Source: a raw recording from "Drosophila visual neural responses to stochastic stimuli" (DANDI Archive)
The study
The authors altered ion channel expression in single cell types of the fly motion-detection circuit and imaged direction-selective T4 (light edges) and T5 (dark edges) neurons in living Drosophila, to ask how input timing relates to speed tuning.

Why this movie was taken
It is one of many recordings, not chosen for what it shows. By its label this female fly is a genetic control: CT1 driver, no manipulation. T4 and T5 carry GCaMP6f, which brightens as calcium rises; two-photon imaging of the optic lobe, 930 nm. Left: fluorescence, fixed contrast. Right: dF/F against each pixel's 25th percentile in the clip, -41.6% (black) to +473.6% (white), so black is not zero change. The clip covers 0-59.69 s (raw frames 1-780 of 12762), 4 averaged per frame, about 0.31 s each, assuming the stated 13 Hz (series header says 3 Hz). 1 px smoothing; enlarged 2x; scale unknown; view may be rotated or mirrored. The session included sine-wave gratings, but stimuli and their times in this clip are not stored. Motion correction can leave black margins or jumps; horizontal stripes or uniform flicker are probably stray stimulus light. Bleaching is uncorrected.

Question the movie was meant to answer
Does T4/T5 calcium change during the session in a control fly, and if so where and when?

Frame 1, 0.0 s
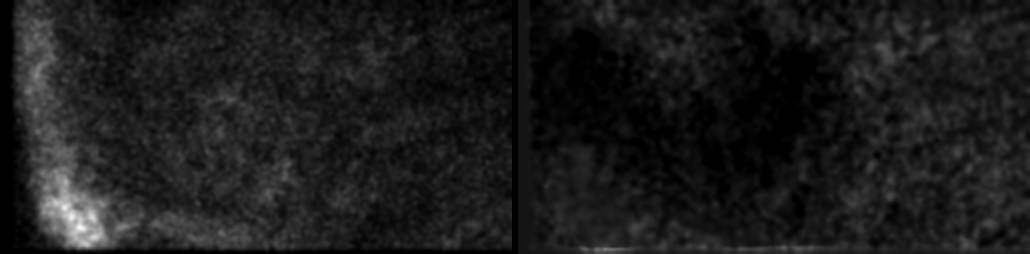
T4 and T5 are the first strongly direction-selective neurons in the fly's motion pathway. From other work, T4 dendrites in the medulla handle moving light edges and T5 dendrites in the lobula handle dark edges. Each compares fast and slow, excitatory and inhibitory inputs from neighbouring points in space. CT1, a wide-field inhibitory amacrine cell, supplies one of those inputs in small, nearly independent compartments, one per column. T4 and T5 axons sort by preferred direction into four lobula plate layers. The study alters ion channels in single input cell types to ask whether input timing sets speed tuning; here CT1 is unmanipulated, so the circuit should behave normally, with GCaMP6f reporting T4/T5 calcium.

At the start, most of the labelled tissue is dim, and no layer or group of terminals stands out as active. A band along one edge, brightest at its corner, has strong raw fluorescence but little dF/F, so it probably holds dense labelled processes or much indicator rather than a calcium transient. Much of the neighbouring tissue lies below its own 25th percentile, meaning it will be brighter for most of the minute. That could be low initial calcium, but a shift in focus or position could do the same.

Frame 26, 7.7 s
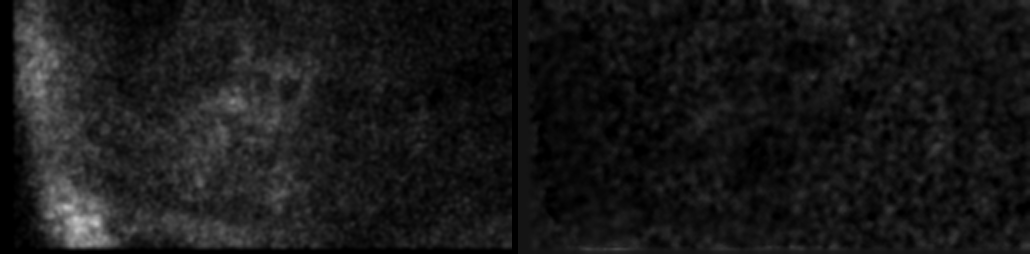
The T4/T5 processes show no convincing calcium response here; what changes is probably which tissue lies in the focal plane. Within the first one to three seconds, a patch of labelled neuropil in the middle of the field goes from barely visible to a mesh with small dark gaps. It then stays that way to 7.7 s, while tissue on the far side from the bright band loses its early excess. dF/F settles near baseline almost everywhere.

A gain in fine structure in one place with a loss in another, and no decay afterwards, fits the brain settling in depth better than a GCaMP6f transient, which would rise and fall over the same processes. A sustained calcium rise in the central patch cannot be excluded. This favours the focus explanation for the low starting values.

The densely labelled band keeps its outline but slowly dims: its corner loses about a quarter of its raw signal by 7.7 s, and the rest, after a quick gain in the first half second, loses somewhat less. A fall this gradual could be calcium returning to rest, bleaching or the same settling in depth, and it shows no distinct response.

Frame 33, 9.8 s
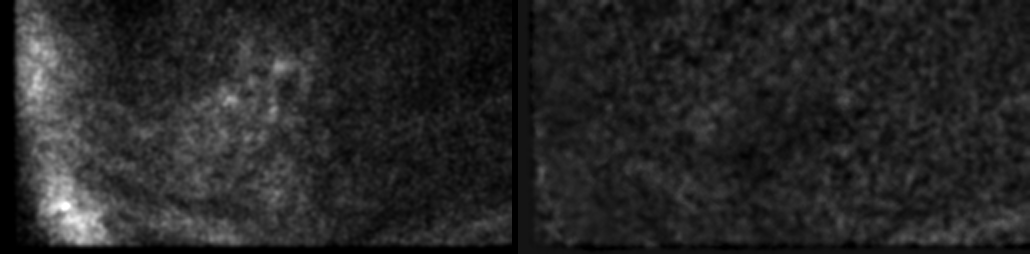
The labelled T4/T5 tissue brightens in several places, with no activity passing from group to group. From about 8.3 s a curved strip of neuropil along the margin, far from the densely labelled corner, emerges from near background, peaks near 9.2 s and stays visible. The corner of the dense band rises alongside it, gaining roughly 30% by 9.8 s, and the band's middle stretch follows from about 9.2 s, gaining over 40%.

Even the dimmest parts of the field gain a small, nearly equal amount of raw signal. That suggests light from the fly's screen reaching the detector, as a brighter stimulus would cause, but it is far too small to explain the strip or the band. A visually driven calcium rise shared by strip and corner is therefore a good candidate, and two other flies in this dataset show local T4/T5 activity at about the same time in their recordings. Tissue entering the focal plane remains possible, because the strip's outline sharpens, although the central mesh hardly shifts sideways. Whether the band decays while its structure stays put would help separate these.

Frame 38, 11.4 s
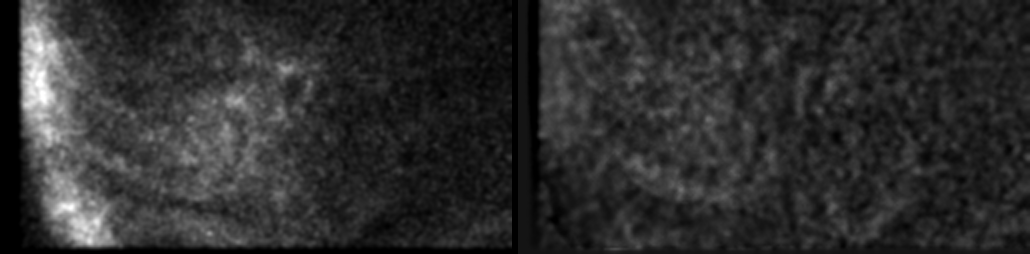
The brain as a whole moves slightly, and one stretch of the dense band brightens abruptly, so a local T4/T5 calcium rise is possible but not established. Until about 11.1 s the band, central mesh and curved strips mostly hold their signal. The marginal strip that emerged at 8.3 s then fades a little, and streaks of dF/F beside the mesh suggest the alignment is briefly imperfect.

By 11.4 s the part of the band away from the corner gains about 40% in a single 0.3 s step, while the corner gains under 10%. That unevenness argues against stray light or a change in excitation alone. GCaMP6f can rise this fast, so synchronous input to one group of T4/T5 processes could produce it. But the tissue edge shifts at the same moment, and dF/F also rises along an arc beneath the central mesh, where displaced neuropil could mimic activity. The mesh itself stays aligned, so sideways drift is unlikely; movement in depth, carrying denser processes into the plane, remains a real alternative. Decay with the band's structure unmoved would favour calcium.

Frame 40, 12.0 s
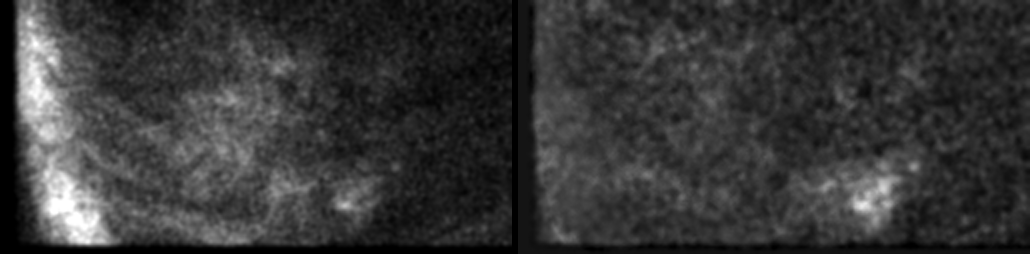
A localised calcium rise in T4/T5 processes is now the best reading, and it appears to spread or pass through neighbouring parts of the neuropil. At 11.7 s a diffuse patch beyond the central mesh, quiet at 11.4 s, gains dF/F. By 12.0 s the strongest signal has moved farther from the mesh and broken into bright puncta, probably clusters of terminals or dendrites, with a weaker remnant behind it.

The mesh stays nearly in place and the tissue edge shifts slightly the opposite way, so sideways drift does not explain this advance. Tilted tissue sliding through focus still could. T4/T5 processes are arranged retinotopically, so a moving edge should activate adjacent columns in turn; whether one was shown here is unknown.

The dense band's corner brightens after its farther stretch did, and the arc beneath the mesh fades. Both could belong to the same sweep, so the arc I attributed to displacement may partly have been activity.

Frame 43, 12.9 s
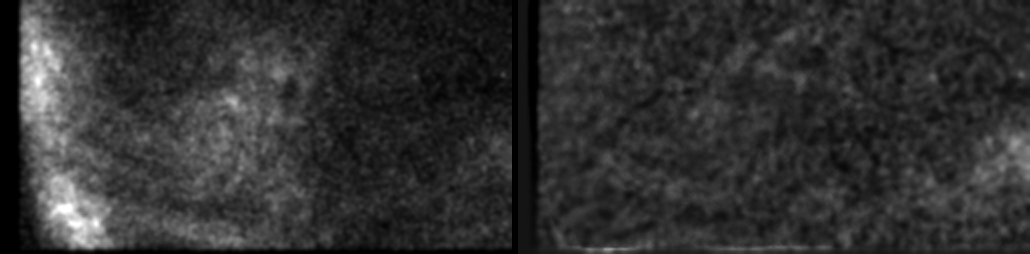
A calcium signal passes along a curved strip of T4/T5 processes, with neighbouring groups activated in turn and each falling quiet within roughly 0.6 to 0.9 s. At 12.3 s the puncta active at 12.0 s stay bright nearly in place while a second cluster lights up just beyond them. By 12.6 s the first has faded and the signal extends to the margin. By 12.9 s only the marginal end remains active.

Adding new clusters while older ones decay in place argues for sequential recruitment rather than one bright object drifting. The rapid decline suits GCaMP6f, and the central mesh barely moves, so tissue sliding through focus is now less likely, though small shifts persist. The dense band also dims with its structure kept, supporting some real calcium in its earlier rise.

Such a sweep is what a moving edge or grating should produce in a retinotopic array, but the stimulus is unknown. The marginal strip's appearance at 8.3 s may therefore have been partly activity.

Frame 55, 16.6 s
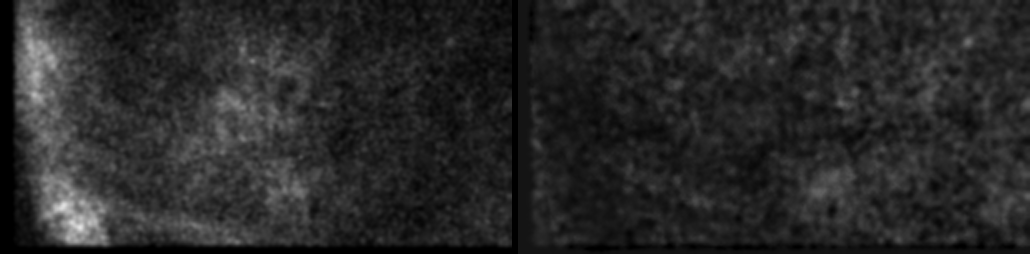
The sweep of T4/T5 activity ends: the marginal processes still active at 12.9 s are back near baseline by 13.5 s and show no comparable response through 16.6 s. A drop this quick, with the central mesh still in view, supports a brief calcium transient there. It suggests the drive to these cells was short and had passed on, though the stimulus remains unknown.

A weaker signal then builds in a small patch of neuropil beside the mesh. It is faint around 14.8 s, a compact streak at 16.0 s and a broader patch at 16.6 s, without advancing toward the margin. This could be modest calcium in a few neighbouring columns, but a small change of plane would look similar.

The dense band dims gradually over the whole interval. That is slower than the sweep's decay, so lingering calcium decline, bleaching or drift in depth could all contribute, which makes its earlier rise weaker evidence for activity.

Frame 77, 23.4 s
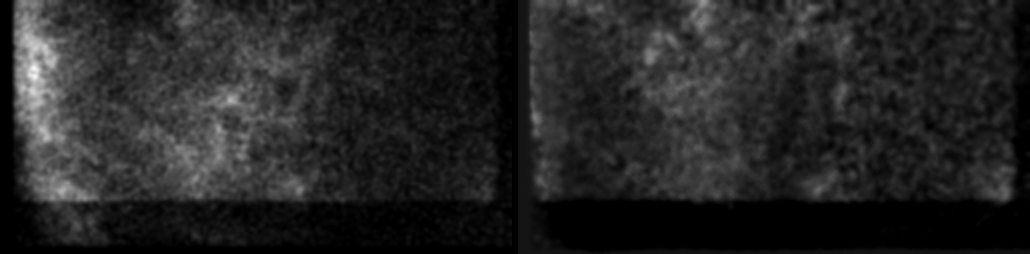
The brain appears to lurch at the end of this interval, after about 6 s with no new sweep of T4/T5 activity. From 16.6 to 22.2 s the dense band and central mesh largely hold. The small patch beside the mesh narrows to a compact spot but persists in place, unlike the sweep, whose groups fell quiet within a second. That makes a brief transient unlikely there; a denser process brought into focus or sustained calcium in a few cells would both fit. A separate patch of neuropil between band and mesh, away from the densely labelled corner, brightens at 18.5 s by about 40% and is back down by 19.1 s. It is the one brief local event here, and could be a short calcium rise or a momentary change of plane.

The same patch begins to rise again from about 22.2 s. By 23.4 s motion correction leaves a wide empty margin that cuts off the band's corner, so the corner's loss is missing data, not falling calcium. The mesh stays aligned but looks sharper, the rest of the band brightens by roughly 30% within one 0.3 s step, and dF/F rises broadly between band and mesh. Calcium may be rising in these processes, but a plane change from the same movement, perhaps a muscle contraction, is at least as likely. Decay while the brain holds still would favour calcium.

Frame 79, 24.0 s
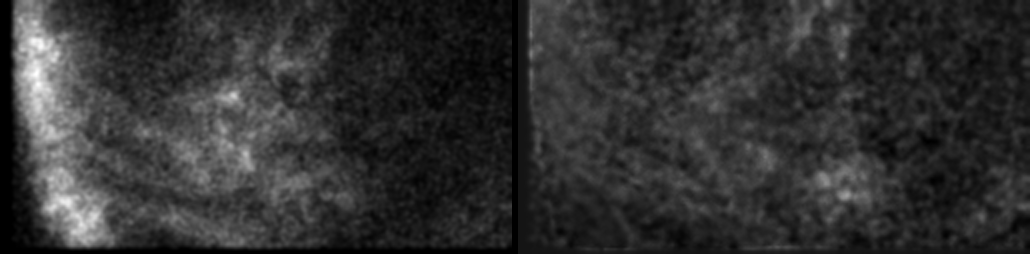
The brain settles back after its lurch, and a small group of T4/T5 processes just beyond the central mesh probably begins a calcium rise. By 23.7 s the missing tissue is back, with the dense band's corner bright again, confirming that its loss was missing data. The dF/F gain in the neuropil between band and mesh weakens, so that part was probably mostly movement rather than calcium. The mesh and dense band do not follow it down: both keep climbing, and by 24.0 s the band's middle is about 60% brighter than just before the lurch. A rise that outlasts the displacement makes some calcium there more plausible, though a lasting change of depth would look the same.

The patch beyond the mesh stays nearly in place as the brain returns, then by 24.0 s broadens into a cluster of puncta. Growth while the mesh roughly holds its position favours GCaMP6f reporting input to a few neighbouring columns, though a residual focus change remains possible.

Movement, a brighter band and then puncta beyond the mesh resembles the sequence before the 12 s sweep. Activation of the next groups toward the margin, with decay here, would support another sweep.

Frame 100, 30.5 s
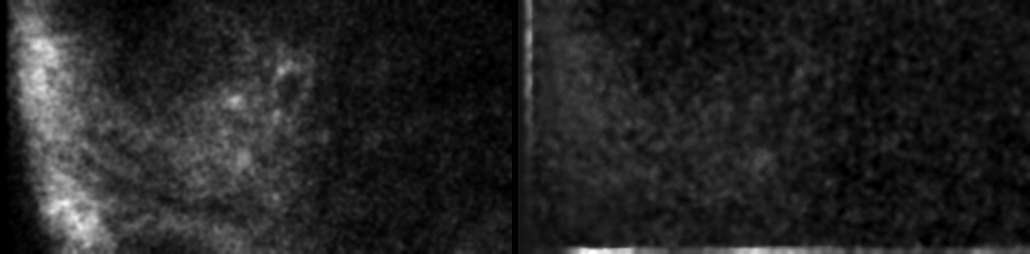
A second, weaker sweep of T4/T5 activity passes toward the margin, this time in two parallel strips, and the circuit then goes quiet. At 24.3 s the puncta just beyond the mesh move on to a brighter cluster farther out, in the strip that carried the 12 s sweep, while a second group lights up in a neighbouring strip alongside it. By 24.6 s both signals have spread outward and dimmed, by 25.2 s only a diffuse gain near the margin is left, and by 26.2 s that is gone. Both strips advance the same way, and dF/F in the first peaks near 220%, against about 320% at 12 s. Decay in one group with a rise farther along is what I said would support another sweep. Two adjacent strips answering the same motion with different strength fits retinotopic T4/T5 layers that share one visual map but prefer different directions; the stimulus remains unknown.

A small spot beside the mesh stays raised until about 27 s, then fades, so it could be slower calcium or a focus change. The dense band climbs until about 25.5 s and then declines over several seconds with its structure kept. Some calcium decay is plausible, but this is slower than the sweep, and drift or bleaching could contribute. The dimmest parts of the field also lose signal from about 24 to 29 s, probably as the screen darkens. From 28.3 s no group stands out; the bright dF/F edges are motion-correction margins.

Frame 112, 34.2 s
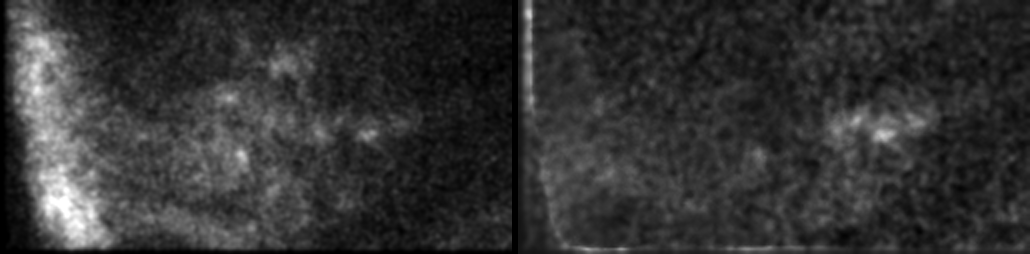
A third sweep crosses the T4/T5 array in the opposite direction, from the margin toward the central mesh, and its strongest responders lie in a different strip. The tissue beyond the mesh stays quiet until about 32.3 s. By 32.9 s processes at the margin light up, by 33.5 s a row of puncta farther in is active while the marginal end has faded, the row peaks at 33.8 s with dF/F near 350%, and by 34.2 s weaker activity lies nearer the mesh. Because the mesh barely moves and each group decays as the next rises, GCaMP6f is most simply reporting sequential input to neighbouring columns; movement is a weaker explanation.

This row is the neighbouring strip that responded only weakly at 24.3 s. The strip that led both outward sweeps now shows a fainter, diffuse gain, near 100% dF/F, moving inward alongside it. A reversal of travel that swaps the stronger strip is what direction-selective terminals should produce. In the lobula plate, T4/T5 axons in the adjacent layers A and B prefer on average opposite directions, front-to-back and back-to-front (PMC8769539), whereas dendrites of all subtypes intermingle. The two strips are therefore probably neighbouring lobula plate layers, though the anatomy is not marked here.

The dimmest parts of the field brighten slightly from about 32.6 s, probably as the screen does. The dense band brightens at 34.2 s, mainly toward its corner, as the front nears the mesh. That could be calcium, but the imaged edge shifts too.

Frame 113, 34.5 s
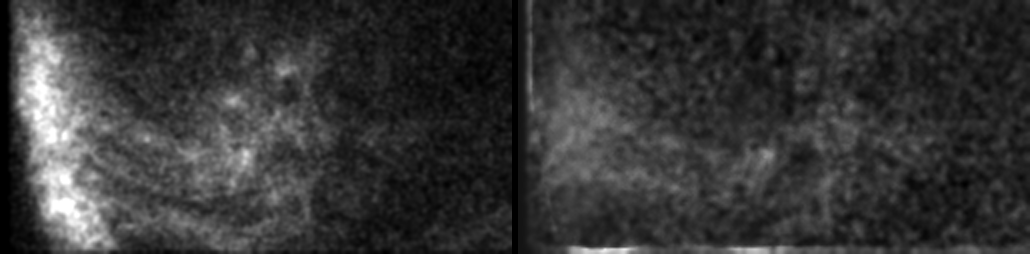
The third sweep ends as activity may pass to the dense band, but the brain moves in the same step. The row of puncta bright at 34.2 s is almost gone 0.3 s later, leaving only a faint, diffuse dF/F gain at the mesh's near edge. That suits a front reaching the mesh. The drop is about twofold, like the step before it, and GCaMP6f signals in dendrites can halve in roughly 0.3 s (derived from PMC5138832), so no loss of focus is needed to explain it.

Some movement is evident: curved fibres between band and mesh become distinct, the mesh's gaps sharpen, and the imaged edge shifts, although the mesh stays aligned.

The band meanwhile brightens by about a third along its middle in this one step, away from the corner that led at 34.2 s and has stopped rising, with dF/F spreading into adjacent neuropil. Near 12 s the order was the reverse: this stretch, then the corner, then the outward sweep. That mirror image hints at one pattern crossing both regions in opposite directions, but a change of plane could also lift the band. Decay there with the fibres still sharp would favour calcium.

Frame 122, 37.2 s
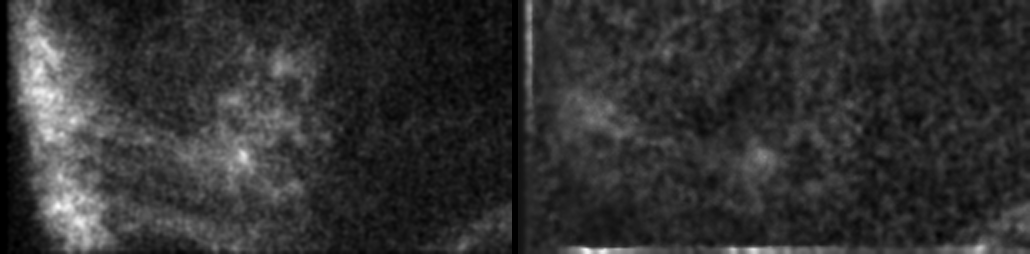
The rise passes along the dense band before it subsides, and no new sweep follows through the T4/T5 processes beyond the mesh. After the corner (34.2 s) and the middle stretch (34.8 s), the far end of the band peaks at about 35.4 s, the reverse of the order near 12 s. The stretch toward the corner dims first, by 35.1 s, and the rest fades more gradually to 37.2 s. An ordered peak along one structure is hard to get from a uniform change of light, and suggests that the sweep continues through retinotopic processes here. The fibres beside the band fluctuate in sharpness, and the decline is slower than in the sweeps, so a tilting plane or slow recovery of many overlapping responses could contribute.

A diffuse patch of neuropil between the far end of the band and the mesh also brightens from about 35.1 s and fades by 37.2 s; it could be the same activity or tissue passing through focus.

Two local signals remain. A compact spot at the mesh's edge stays raised, perhaps sustained calcium in a few processes, or a dense process in focus. The curved marginal strip becomes clearer from about 36.3 s and gains dF/F by 37.2 s. Its gradual appearance as a defined structure suits a focus change, though early activity at the margin is possible; inward spread would support a sweep.

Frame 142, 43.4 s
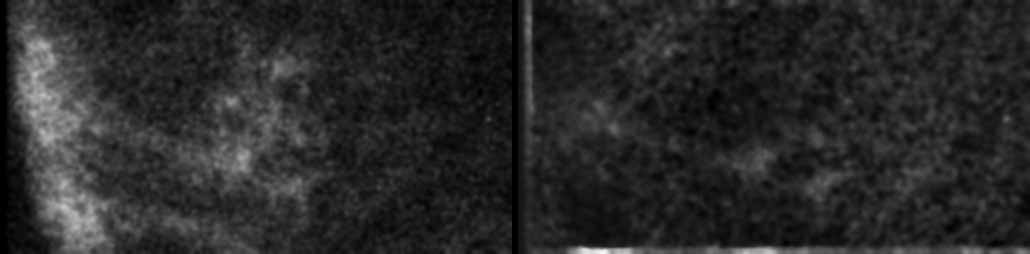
The T4/T5 array stays quiet for about 6 s, with no sweep crossing it. The curved marginal strip, still clear at 38.2 s, has faded by 39.4 s without any activity spreading inward. It therefore fails my test for a new sweep, and a brief pass through the focal plane fits better, though an isolated calcium rise at the margin remains possible.

The spot at the mesh's edge persists and is weaker by 43.4 s, while a second small group of processes farther along the mesh's edge emerges faintly from about 39.4 to 40.3 s and is clearest at 42.5 s. Both last for seconds, unlike the sweeps. Slow calcium in a few cells or a small depth drift would explain them equally well; passage of a brief stimulus would not.

The dense band keeps dimming slowly with its outline intact, and the dF/F patch on its inner side weakens. Some residual calcium may be clearing, but this long after 34.5 s bleaching or drift probably contributes.

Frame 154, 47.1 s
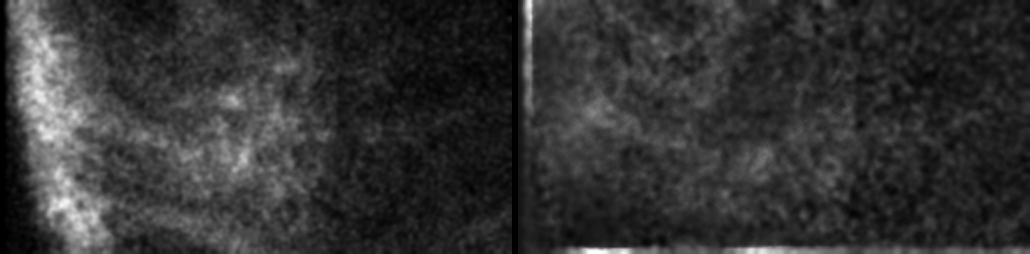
A fourth sweep crosses the T4/T5 array, travelling from the margin toward the central mesh like the third and led by the same strip. After a quiet stretch to 44.6 s, processes at the margin light up by 45.2 s. By 45.8 s that group has dimmed and a row of puncta farther in is strongly active, above 300% dF/F, with a weaker, diffuse gain in the neighbouring strip, the one that led the outward sweeps. At 46.5 s activity is fainter and nearer the mesh, and by 47.1 s it is gone. Successive rise and decay again favour GCaMP6f reporting sequential drive to neighbouring columns. The whole image, mesh included, is displaced slightly from 45.2 to 46.5 s, but far less than the distance the activity travels.

It follows the third sweep by about 12 s, much as the two outward sweeps were spaced. Other flies in this dataset show T4/T5 activity in the same time windows of their recordings, which makes a shared visual stimulus far likelier than spontaneous activity. The same strip again giving the stronger response to inward travel strengthens the case for direction-selective layers.

The dense band's middle gains about 60% by 47.1 s and the mesh brightens too, as after the third sweep. This could be calcium arriving next, but an arc of fibres sharpening beneath the mesh at 46.5 s shows that the tissue moved too.

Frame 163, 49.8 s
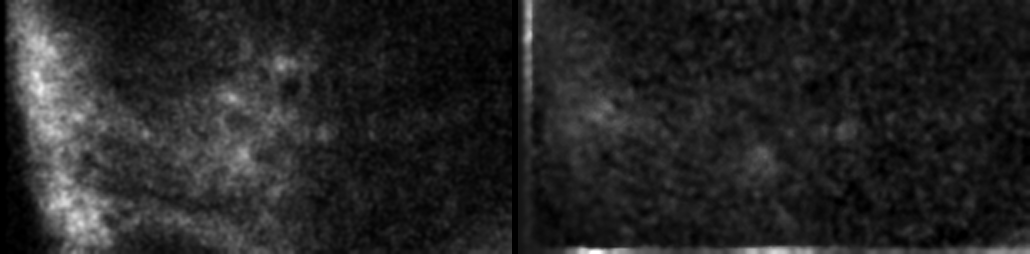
The broad rise that followed the fourth sweep subsides, and no new sweep crosses the T4/T5 processes beyond the mesh. dF/F over the neuropil between band and mesh falls mostly by 48.6 s and more slowly after that, shrinking to a patch on the dense band's inner side. The band dims modestly with its outline intact. This repeats the slow decline after the third sweep, so the band region probably carries some calcium linked to the same events. GCaMP6f in many overlapping processes, recovering at different times, could explain why it fades over seconds while each sweep group fades within one. But the mesh's gaps sharpen from about 48.0 s, so the plane was still settling and part of the decline may be movement.

The spot at the mesh's edge stays raised, and the second small group farther along reappears weakly by 49.8 s. Their return at the same sites suggests fixed structures, either dense processes in focus or a few cells with sustained calcium.

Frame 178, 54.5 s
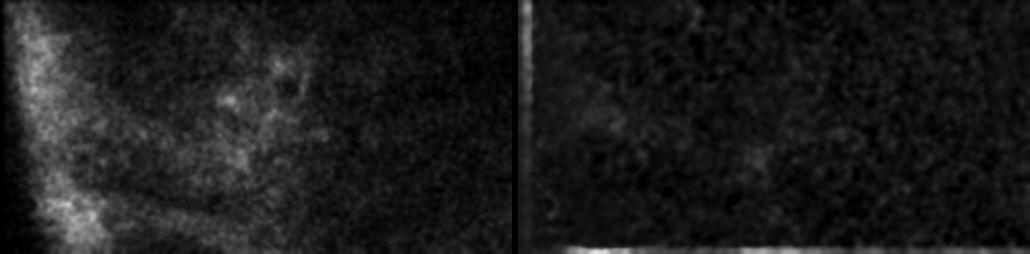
The T4/T5 array beyond the mesh stays quiet for almost 5 s, while processes in the dense band continue their slow return toward baseline. The band's middle stretch dims gradually from 49.8 to 54.5 s, but its corner keeps most of its raw signal. That unevenness argues against bleaching or a drop in excitation as the only cause. The dF/F patch on the band's inner side fades alongside, so residual GCaMP6f signal from the last broad rise is probably clearing, although a slight tilt of the plane could also dim one stretch selectively.

The spot at the mesh's edge persists to 53.5 s and is weaker by 54.5 s. The second small group loses its compact form by 50.5 s, and a faint strand of processes is visible there intermittently until 53.5 s. The mesh keeps its gaps, with one rim clearer at the end, so small depth changes could explain these fluctuations; no neighbouring groups are recruited in sequence.

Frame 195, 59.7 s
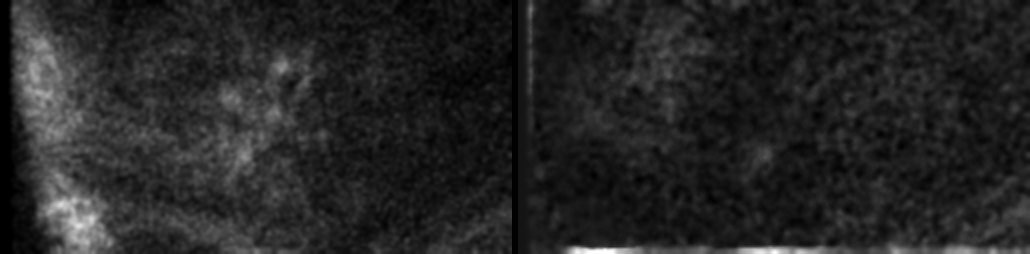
The curved marginal strip and the dense band's corner brighten together, but T4/T5 activity does not sweep inward from the margin. After quiet to 56.3 s, tissue at the margin gains signal from about 56.6 s and has roughly doubled by 57.5 s; the strip is a defined structure by 58.8 s and still visible, somewhat weaker, at 59.7 s. Over the same period the band's corner rises by about 30%, peaks near 58.8 s and begins to fall. No row of puncta follows toward the mesh, and neither of the strips that carried the sweeps responds clearly.

Strip and corner also rose together at 8.3 s, again as the dimmest parts of the field gained a small uniform signal, probably because the screen brightened. That repetition, and T4/T5 activity in other flies' recordings at the same late time, make a stimulus-driven response more likely than it looked at first, perhaps in processes preferring another direction than the sweep strips. It does not exclude focus: the image is displaced slightly from 56.9 to 58.8 s, and the strip persists longer than any sweep group.

By 59.7 s dF/F rises diffusely between dense band and mesh while the mesh's gaps blur, so movement could produce that part, and the clip ends before any decay could test for calcium. The spot at the mesh's edge also returns, again at its fixed site.

